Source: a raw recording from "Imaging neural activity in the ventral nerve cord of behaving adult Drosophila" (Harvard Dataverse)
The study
The authors open the dorsal thorax of adult female flies and use two-photon imaging to record nerve cord neurons and neck-connective axons while the tethered fly moves on an air-supported ball.

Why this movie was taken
It is one whole trial of many, collected to ask what Moonwalker Descending Neurons (MDNs) do during natural behaviour; earlier work showed that artificially activating them makes flies walk backward. Left: x-z cross-section of the neck connective, MDN > GCaMP6s (cyan, calcium) and tdTomato (red, activity-independent); white is both. Cyan rising relative to red reports calcium; changes shared by both suggest tissue motion, which is not corrected. Spots are not individually identified and may include other axons. 0.145 µm/px horizontally; depth scale unknown. Right: infrared side view, scale unknown; yellow is a computed tint on pixels that moved; black where video is missing (it covers 0.8-245.4 s). 300 frames, 0.821 s apart, 0-245.4 s, each a smoothed mean of 2 scans beside one video snapshot, so steps and walking direction are not resolved. No air puff was detected. There is no control group, and the trial was not chosen for its content.

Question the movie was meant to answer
Does calcium in these axons change over the trial, and how do any changes relate to the fly's movement?

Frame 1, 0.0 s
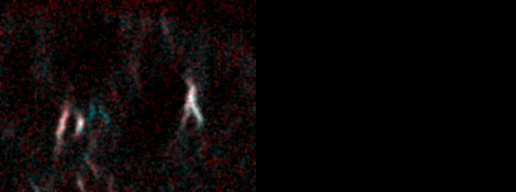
Moonwalker Descending Neurons carry commands from the brain to the leg circuits. Earlier work describes two on each side, with cell bodies in the brain [PMC8298091] and axons that run through the neck connective into the nerve cord, and their forced activation makes flies walk backward [PMC7710706]. When such a neuron fires, calcium enters through voltage-gated channels and GCaMP6s brightens, then fades over a second or more, so the reporter smooths bursts of spikes. tdTomato ignores calcium and shows how much of each axon lies in the scanned plane. This trial asks whether the axons become active on their own as the fly moves.

The connective, cut in cross-section, shows two labelled groups about 18 µm apart, probably the left and right descending tracts. One holds two separate profiles, the other is forked, and a faint, GCaMP6s-rich neighbour between the groups is also split in two. All three are split in the same direction, by about 1.5–3 µm, so each is probably one structure caught at two positions by the two averaged scans, not two axons lying side by side. Both reporters are present in the axons, with somewhat uneven balance between copies. One frame cannot separate resting calcium from unequal expression, so this is only a starting reference. Behaviour is unknown because the video has not begun.

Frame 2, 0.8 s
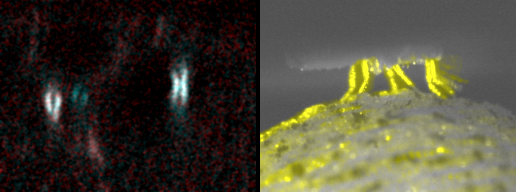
The fly is moving, and its nervous system is moving with it. Now that video is available, motion tint marks several legs and much of the ball's surface, so the legs are probably turning the ball, in a direction that cannot be read here. In the neck connective, both axon groups and their faint GCaMP6s-rich neighbour have shifted together, about 2 µm sideways as well as in depth. A shared shift means the whole connective was displaced, probably by leg and body muscles pulling on the thorax.

Both groups and the neighbour again appear as paired strands, now only about 1–1.5 µm apart. Because three structures double together, this is probably tissue moving between the two averaged scans, not pairs of neighbouring axons. GCaMP6s looks stronger relative to tdTomato in both groups, and the outer profile has lost its tdTomato bias. That fits calcium entering MDN axons on both sides as the fly moves, but tissue that has just moved may expose a different stretch of axon. With movement unseen at 0.0 s, no order of events can be established.

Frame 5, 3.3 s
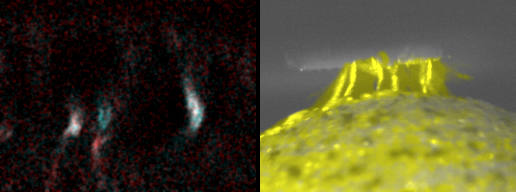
The fly is moving in bouts: it keeps moving through 1.6 s, nearly stops at 2.5 s, when its legs and the ball lose almost all of the motion tint, and is moving again by 3.3 s. The connective settles and shifts with it. During the pause, each axon group and the GCaMP6s-rich neighbour forms one compact profile; as movement resumes, they are displaced together by about 3 µm and become less sharp.

Resumed movement brings no clear calcium rise. The reporter balance changes little across the interval: it is highest at 1.6 s and slightly lower on both sides during the pause and at 3.3 s. The neighbour has brightened since 0.8 s. It is already strong at 1.6 s, while the fly still moves, and looks brightest in the pause, when it is also sharpest. Less smear explains the compact look, but the earlier brightening could be a calcium rise of its own or a better-centred section.

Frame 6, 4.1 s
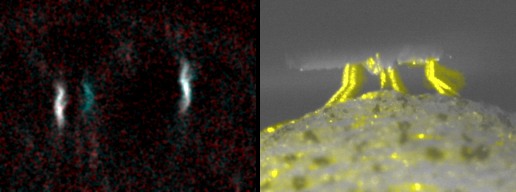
The fly is still moving its legs, but the ball carries much less motion tint than at 3.3 s, so it is probably turning more slowly or the legs are shifting with less drive. As this happens, the connective moves again: both axon groups and the GCaMP6s-rich neighbour travel about 1.5–2 µm the same way and become shallower together, while their spacing changes by less than 1 µm. That is tissue carried along by the body, not axons changing individually.

The axon profiles are now narrow and sharp, and one group gains GCaMP6s and tdTomato together, losing its slight tdTomato bias. A shared gain fits less smear or a better-centred axon, though a small calcium change cannot be excluded. The tdTomato-rich structure beside the neighbour has nearly faded, probably by leaving the scanned plane. The neighbour shows no clear rise, so weaker ball movement brings no convincing calcium response.

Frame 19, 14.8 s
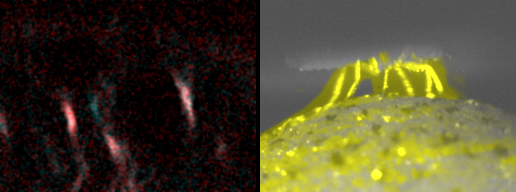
The MDN axons probably lose calcium on both sides as the fly settles into a sustained bout. It first moves in fits, with the ball almost untinted at 6.6 s and only lightly tinted at 9.9 s, and then keeps the ball heavily tinted from 10.7 s onward. Apart from a brief dip at 8.2 s, GCaMP6s stays high relative to tdTomato through the stop-and-go phase. It then sinks step by step in both groups together from 10.7 to 14.8 s, to less than half its starting balance.

The connective moves during this time: by 14.8 s both groups lie deeper and about 1 µm closer together, and tdTomato-rich processes have entered the scanned plane beside the dimmer neighbour. However, the tissue jumps about from moment to moment, whereas the reporter balance slides smoothly for four seconds, at the pace expected when calcium falls and GCaMP6s unbinds it. A changed axon section may exaggerate the last step but is unlikely to account for the whole decline.

At 5.7, 7.4 and 11.5 s, the axons doubled with similar offsets on both sides, supporting displacement between scans. The tdTomato-rich structure's reappearance at 5.7 and 11.5 s likewise supports its having left the plane earlier.

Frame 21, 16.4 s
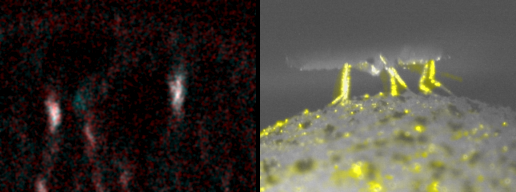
The MDN axons probably begin to regain calcium as the fly's movement weakens. GCaMP6s is at its lowest so far at 15.6 s, on both sides, while the legs still swing and the ball is tinted. By 16.4 s the ball has lost much of its motion tint and the legs sweep through a smaller area, though they are still moving, and GCaMP6s has nearly doubled relative to tdTomato in both groups.

The connective shifts in the same step. Both groups move about 2.5–3.5 µm sideways and become slightly shallower, their spacing widens again by about 1 µm, and the tdTomato-rich process beside the GCaMP6s-rich neighbour fades. A new axon section could therefore contribute to this step. Against position as the whole cause, the preceding fall ran smoothly through several such displacements, and both sides now recover together. At 15.6 s, one group split in two and the other gained a bent tail, probably because the tissue moved between the averaged scans.

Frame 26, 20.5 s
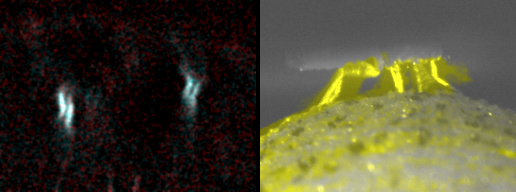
The MDN axons probably fill with calcium as the fly stops, and keep that calcium as it restarts. Leg and ball tint nearly vanish at 17.2 s and stay low through 18.9 s, movement resumes at 19.7 s, and by 20.5 s the legs sweep widely and the ball is heavily tinted. GCaMP6s continues the gain begun at 16.4 s: it rises sharply in both groups at 17.2 s, climbs a little further while the fly is still, and tilts slightly more at 19.7 s.

The still period is a good test, because both groups hold their position to within a fraction of a micrometre from 17.2 to 18.9 s while the balance stays high and edges upward. Calcium therefore rises mainly around the stop, with only a small extra change at movement onset. Exactly which stretch of axon is sampled is not fixed even then, since the tdTomato-rich process fades from 17.2 to 18.9 s with the legs still. By 20.5 s both groups have shifted sideways and doubled, probably through movement between scans, and the neighbour has almost disappeared.

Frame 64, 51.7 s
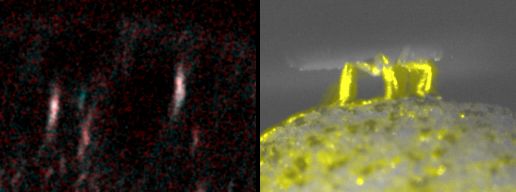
The MDN axons probably go through two further calcium rises on both sides, and only one lies near a stop. GCaMP6s falls for four seconds after 20.5 s, to a low at 24.6 s, and then recovers unevenly to its strongest balance so far at 33.7 s, in the middle of active movement with the legs swinging and the ball tinted. It declines over about six seconds to another low at 40.2 s and climbs again to a second high at 45.2–46.0 s. The fly nearly stops only afterwards, at 46.8 s, moving mainly one foreleg, so that rise came before the pause. By 51.7 s movement is back and tdTomato dominates.

Both reporter states occur with the ball heavily tinted, so axon calcium is not simply following leg activity. Body movement is violent at times: both groups double by about 4 µm at 41.0 s, and tdTomato-rich processes come and go, present at 25.4, 36.1 and 51.7 s in opposite reporter states. Yet the balance rises and falls over seconds and in step on the two sides, which calcium explains better than tissue jumping between frames.

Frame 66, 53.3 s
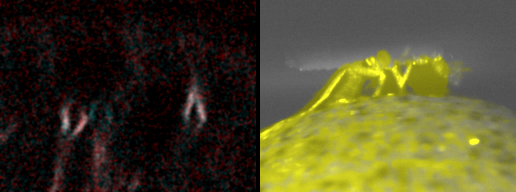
The fly moves harder, and its body now drags the nerve cord within a fraction of a second. Its legs sweep a wider area at 52.5 s, and by 53.3 s the ball is tinted almost throughout and its speckles smear, so it is probably turning much faster. Both axon groups are displaced about 2–4 µm to the same side and deeper. Each splits into two copies about 1.5–2.5 µm apart, and the GCaMP6s-rich neighbour doubles similarly, which fits the connective jumping between the averaged scans.

This vigorous burst brings no convincing MDN calcium rise. tdTomato still leads in both groups, and the balance is almost unchanged since 51.7 s, although each axon's signal is now divided between two positions. In one group, one copy is paler and the other richer in tdTomato. If both are the same axon, GCaMP6s is probably too slow to explain that contrast, which favours a position effect. Another tdTomato-rich process also appears deeper, suggesting that the sampled tissue has changed. A small calcium change could remain hidden.

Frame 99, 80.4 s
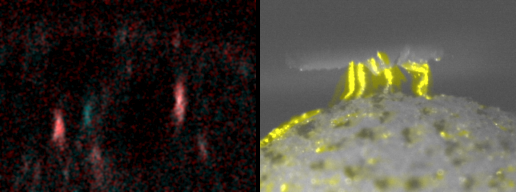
The MDN axons undergo a strong calcium rise on both sides and then their deepest fall so far. GCaMP6s is low at 54.2 s, is climbing at 57.5 s and peaks at 59.1 s, at least as high as at 33.7 s. At 57.5 s the rise looks one-sided, with one group bright and GCaMP6s-rich and the other stretched into strands of mixed balance; by 58.3 s both are GCaMP6s-rich, so the imbalance is brief. The fly is moving at 57.5–59.1 s, with the ball tinted. Both groups are near balance at 62.4 s, and GCaMP6s then sinks for some twelve seconds, staying very low to 79.6 s.

Position explains this poorly. At 80.4 s, both groups have nearly the same sideways position and depth as at 57.5 s and similar deep tdTomato-rich processes are in the plane, yet the balance is opposite. The neighbour stays GCaMP6s-rich, so the reporter has not faded everywhere.

The long low stretch coincides with almost uninterrupted movement and a heavily tinted ball, and GCaMP6s is still low when the ball nearly stops at 80.4 s. Sustained movement therefore does not require high MDN calcium. A specific action or turn could matter, but direction is unreadable.

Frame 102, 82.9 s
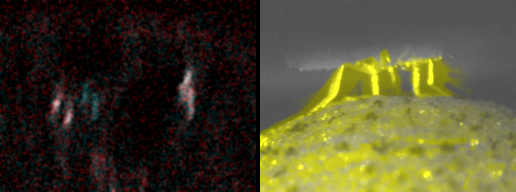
The MDN axons probably regain calcium on both sides as the long run breaks up into stops and starts. After the near-stop at 80.4 s, the legs sweep widely and the ball is heavily tinted at 81.3 s, both are much quieter at 82.1 s, and strong movement returns at 82.9 s. GCaMP6s gains on tdTomato throughout: both axon groups are slightly paler at 81.3 s, clearly more so during the lull, and one gains a little more at 82.9 s, although tdTomato still leads.

The gain therefore spans two slow moments with a burst between them, and a slow reporter cannot say which of these started it. Position also changes: both groups shift about 2–2.5 µm sideways and become shallower by 82.1 s, then return roughly half of the way by 82.9 s while both remain shallower than at 80.4 s. The balance does not revert with the sideways return, which favours calcium, but the depth change leaves a new axon section possible. Doubling in both bouts, including the neighbour at 82.9 s, again fits tissue displacement between scans.

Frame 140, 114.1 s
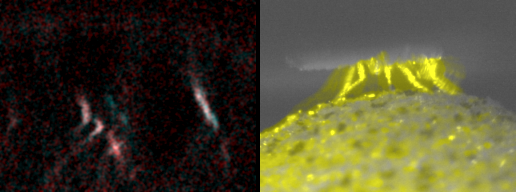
The MDN axons undergo their largest calcium swing so far, on both sides at once. The gain at 82.9 s fades by 87.0 s, when tdTomato leads again. GCaMP6s then climbs from 88.7 s, through a near-stop at 90.3 s, to a peak at 92.0 s as vigorous movement returns. It is about five times stronger relative to tdTomato than at the low near 75 s. By 93.6 s it is already declining, though both groups are still bright and GCaMP6s-rich, and by 97.7 s tdTomato leads. A second rise peaks at 100.2 s with no stop before it, a weaker one follows near 106 s, and tdTomato regains ground by 109.2 s.

Position is a weak explanation. At 90.3 s the axons lie in sharp single profiles, at 92.0 s they are doubled, and they are GCaMP6s-rich in both; the neighbour shows no matching surge. A different axon section could still shape individual frames.

Apart from that near-stop the fly stays active, and its smeared, heavily tinted ball at 109.2 s suggests fast turning without high GCaMP6s. A specific action may therefore matter more than vigour. By 114.1 s the body has pulled both groups about 2–4 µm sideways and deeper, with no comparable calcium signal.

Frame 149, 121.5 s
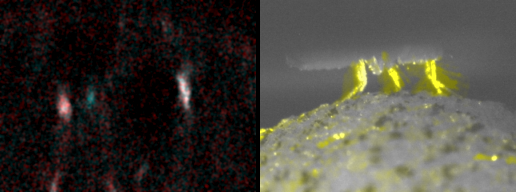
The fly sustains vigorous movement and then eases, while MDN calcium may sink during the run and begin to recover on one side. The body first releases the connective: by 114.9 s both axon groups have returned about 3–5 µm sideways and each is a single profile. They stay single at 116.5 and 119.0 s even as the ball smears, probably from fast turning, so tissue displacement does not simply scale with leg drive.

The reporters are near balance in both groups at 116.5 s, but tdTomato leads by 119.0 s. The groups have almost the same sideways position and depth at both times, which favours a modest calcium fall. However, the deep tdTomato-rich processes have left the plane and the neighbour is dimmer, so a new axon section remains possible.

By 121.5 s the ball is nearly untinted, though legs still move. One group is near balance while the group beside the neighbour stays tdTomato-rich, so at this moment easing brings no clear bilateral calcium rise.

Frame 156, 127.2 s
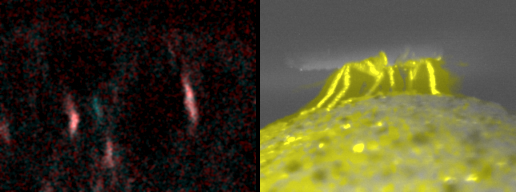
MDN calcium probably sinks again during sustained movement, after a brief recovery on both sides. As the fly restarts at 122.3 s, its legs sweeping widely and the ball tinted once more, both axon groups are near reporter balance, so the one-sided recovery at 121.5 s has become bilateral. The group beside the neighbour is still pale at 123.1 s. By 124.8 s tdTomato leads on both sides, and it stays ahead through 127.2 s while the ball remains strongly tinted.

Position explains this poorly: both groups and the neighbour lie almost where they were at 123.1 s when seen again at 125.6 s, yet the axons have lost GCaMP6s while the neighbour stays GCaMP6s-rich. The deep tdTomato-rich process leaves the plane by 125.6 s, but its return at 126.4–127.2 s does not restore the balance. A new axon section remains possible. All three structures double by about 2 µm at 124.8 s, again fitting displacement between scans. The fall resembles that at 116.5–119.0 s, so vigorous running alone probably does not require high MDN calcium.

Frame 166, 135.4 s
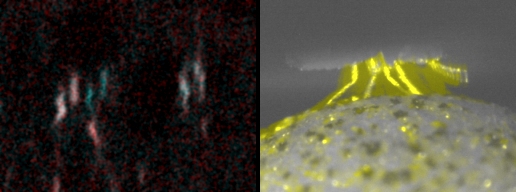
The MDN axons probably regain calcium on both sides as a long run gives way to slower movement. The fly keeps turning the ball strongly through 134.6 s, and tdTomato leads in both axon groups for most of that time. They pale slightly at 129.7–131.3 s, but this reverses by 133.0 s. GCaMP6s then climbs step by step from 133.8 s, while the ball is still heavily tinted. By 135.4 s the ball carries much less tint, though legs still move and one foreleg is stretched clear of it, and both groups have reached near-balance, the group farther from the neighbour closest to it.

Smear alone does not explain the change: the connective also jumped between scans at 133.8 s, doubling axons and neighbour, yet tdTomato still led. A deep tdTomato-rich process reappears at 135.4 s without paling. The groups have become shallower, and the two copies beside the neighbour differ in balance, so position contributes. The climb started before the slowing, and the similar slowing at 121.5 s gave only a small and uneven rise, so slowing alone is not a reliable trigger.

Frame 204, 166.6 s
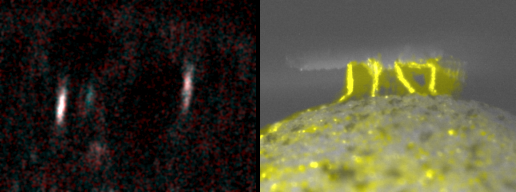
The MDN axons probably take up calcium on both sides, lose it for more than ten seconds, and start to regain it abruptly at the end. The balance reached at 135.4 s holds to 138.7 s, then drops to a low at 142.9 s. After the fly slows at 143.7–144.5 s, both groups turn GCaMP6s-rich by 146.1 s and peak at 147.8–148.6 s, with the ball moving again. GCaMP6s is already past its peak at 151.0 s, when the fly nearly stops and mainly moves a foreleg clear of the ball, so that stop brings no new rise. By 155.9–165.8 s vigorous movement is back and tdTomato dominates. At 166.6 s, with legs still swinging, GCaMP6s returns within one frame, strongly beside the neighbour but only partly in the opposite group.

The two sides follow each other for most of this time, and the neighbour shows no matching surge, which favours calcium in the MDN axons. The GCaMP6s-rich axons do often lie shallower, but spacing differs by less than 1 µm, and both groups occupy nearly the same place at 144.5 and 147.8 s with clearly different balance. Position may shade the change but probably does not make it. One slow spell precedes a rise here and another does not.

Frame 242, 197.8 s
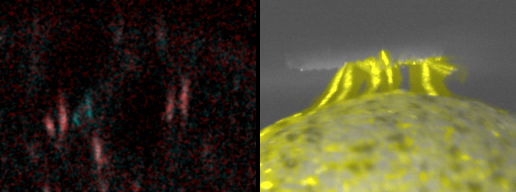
The MDN axons probably complete the calcium rise that began at 166.6 s, lose it within a few seconds, and later make weaker, shorter gains. GCaMP6s catches up in the far group by 167.4 s and stays high on both sides to 169.9 s, while the fly slows a little at 168.3 s. tdTomato leads on both sides by 171.5 s and mostly stays ahead through 191.3 s, apart from a paler strand in the far group at 177.3 s and a small bilateral rise near 185 s. Both groups are paler again at 192.9–193.8 s, more so in the far group, just after the legs slow at 191.3–192.1 s; tdTomato dominates by 197.8 s.

The rise is hard to explain by position, since both groups lie almost exactly where they were at 163.4 s when seen at 169.1 s, yet GCaMP6s is more than twice as strong relative to tdTomato. At 197.8 s the neighbour is clearly GCaMP6s-rich, so general reporter loss is unlikely.

The ball is heavily tinted at 187.1, 192.9 and 197.8 s across different reporter states, so vigour at a given moment does not predict MDN calcium. At 197.8 s both groups and the neighbour double by about 2 µm, as the connective moves between scans.

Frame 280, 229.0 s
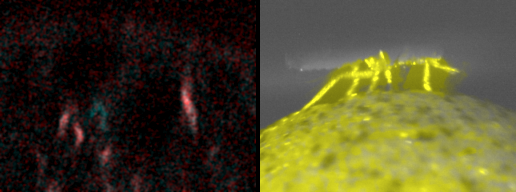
The MDN axons probably stay in a low-calcium state for this half-minute: tdTomato leads in both groups at every moment from 197.8 to 229.0 s. Two small rises, near 202 and 210 s, fall far short of balance. The neighbour stays GCaMP6s-rich, so general loss of the reporter is unlikely, although bleaching confined to these axons cannot be ruled out.

The fly keeps working its legs throughout, slowing and speeding up. The ball is heavily tinted at 202.7, 213.4 and 229.0 s, while it slows most at 209.4 s, just before the second small rise. Otherwise the reporter balance barely responds, so sustained walking probably does not require much MDN firing.

The connective keeps moving too. Axons fork or double, both groups shift about 2 µm sideways between 218.3 and 224.1 s, and the deep tdTomato-rich process leaves the plane and returns. Because tdTomato leads through all of this, displacement by itself is a weak explanation for earlier GCaMP6s gains.

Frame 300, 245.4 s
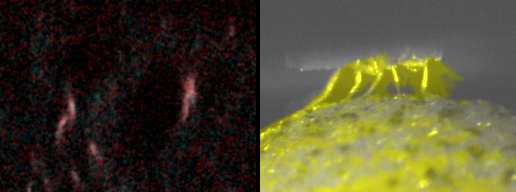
The MDN axons probably undergo one more calcium rise on both sides, then lose it for the rest of the trial. Both groups pale at 231.4 s, with some GCaMP6s-rich stretches, and reach balance at 232.3 s; they lean toward tdTomato at 234.7 s, and tdTomato leads from 237.2 s to the end. The neighbour stays GCaMP6s-rich through 242.9 s without a matching surge.

Position does not account for the rise. At 230.6 s the groups are already shallow and set as wide apart as at 231.4 s, yet tdTomato clearly leads; the balance then shifts while they stay close to that arrangement. At 245.4 s tdTomato leads, but the neighbour is almost gone, so the axon section may differ.

The fly moves its legs at every sampled moment, slightly less at 230.6 s just before the rise, and the ball smears at 239.7–242.9 s without a GCaMP6s gain. Across this trial, MDN calcium probably changes intermittently and on both sides. The rises tend to follow slower moments, but some come without one and some slow moments bring none. A link to backward walking cannot be tested here.

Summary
Moonwalker Descending Neurons (MDNs) carry brain commands through the neck connective to leg circuits. Firing admits calcium, which should raise GCaMP6s relative to tdTomato, with a lag that blurs brief bursts. The fly mostly stepped vigorously, with short near-stops (2.5, 17.2–18.9, 46.8, 82.1, 90.3 and 151.0 s) and milder slowing. Its body repeatedly pulled the connective by 2–4 µm, moving or doubling both axon groups and their neighbour together (41.0, 53.3, 197.8 s).

Through this displacement, the reporter balance rose and fell over seconds in both groups. The main highs were at 20.5, 33.7, 46.0, 59.1, 92.0, 100.2, 147.8, 168.3 and 232.3 s, with a smaller one at 137–139 s. Between them tdTomato led, most deeply at 67–80 s and at every moment from 197.8 to 229.0 s, and it led at the end while the legs still moved. The largest swing, from 75 to 92 s, was about fivefold. Both lows and highs drifted downward late in the trial, which could be less firing or some bleaching.

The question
Axon calcium very probably changes. The two sides vary almost as one (correlation 0.97), and their balance drifts over seconds while tissue position jumps from frame to frame; position and spacing account for at most about 15% of the variation. The axons lie in nearly the same place at 144.5 and 147.8 s, and at 163.4 and 169.1 s, with clearly different balance. The sampled axon section still shapes single frames.

The relation to movement is modest and inverse. Slower leg movement is followed 1–2 s later by higher GCaMP6s (correlation about −0.35, beyond chance in time-shifted comparisons), as after the stops at 17.2 and 90.3 s and the slowing at 144.5 s. Long runs end in low states. But the rises at 33.7, 59.1 and 100.2 s had no near-stop before them, the one at 46.0 s came before its pause, and 62.4 and 151.0 s were followed by falls. A trial from another fly shows a stronger inverse relation; two trials from a third show none. Walking direction is unresolved, so a link to backward walking cannot be tested.

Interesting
First, the two sides change together; the clear imbalances at 57.5, 121.5 and 166.6 s largely evened out within a frame. Gap junctions let MDNs fire synchronously, and forced asymmetric activation skews backward walking into turns [PMC13001486]. I am confident of the shared change; whether coupling or shared input causes it is open. Motion-corrected imaging with MDN gap junctions knocked down would test this.

Second, MDN calcium tends to rise around slowing. MDNs excite Pair1 neurons, whose activation arrests forward walking in adults [PMC8298091], so MDN firing might help interrupt runs; alternatively, slow moments could be turns or attempted reversals. My confidence in the association is moderate here, low across flies. Aligning many trials to ball velocity would test it.

Third, a GCaMP6s-rich neighbour between the groups showed no matching surges, only a weak shared variation, and a similar one is visible in trials from two other flies. It is probably a recurring element of this driver line expressing little tdTomato. Tracing it through a volume, or stochastic single-cell labelling, would identify it.

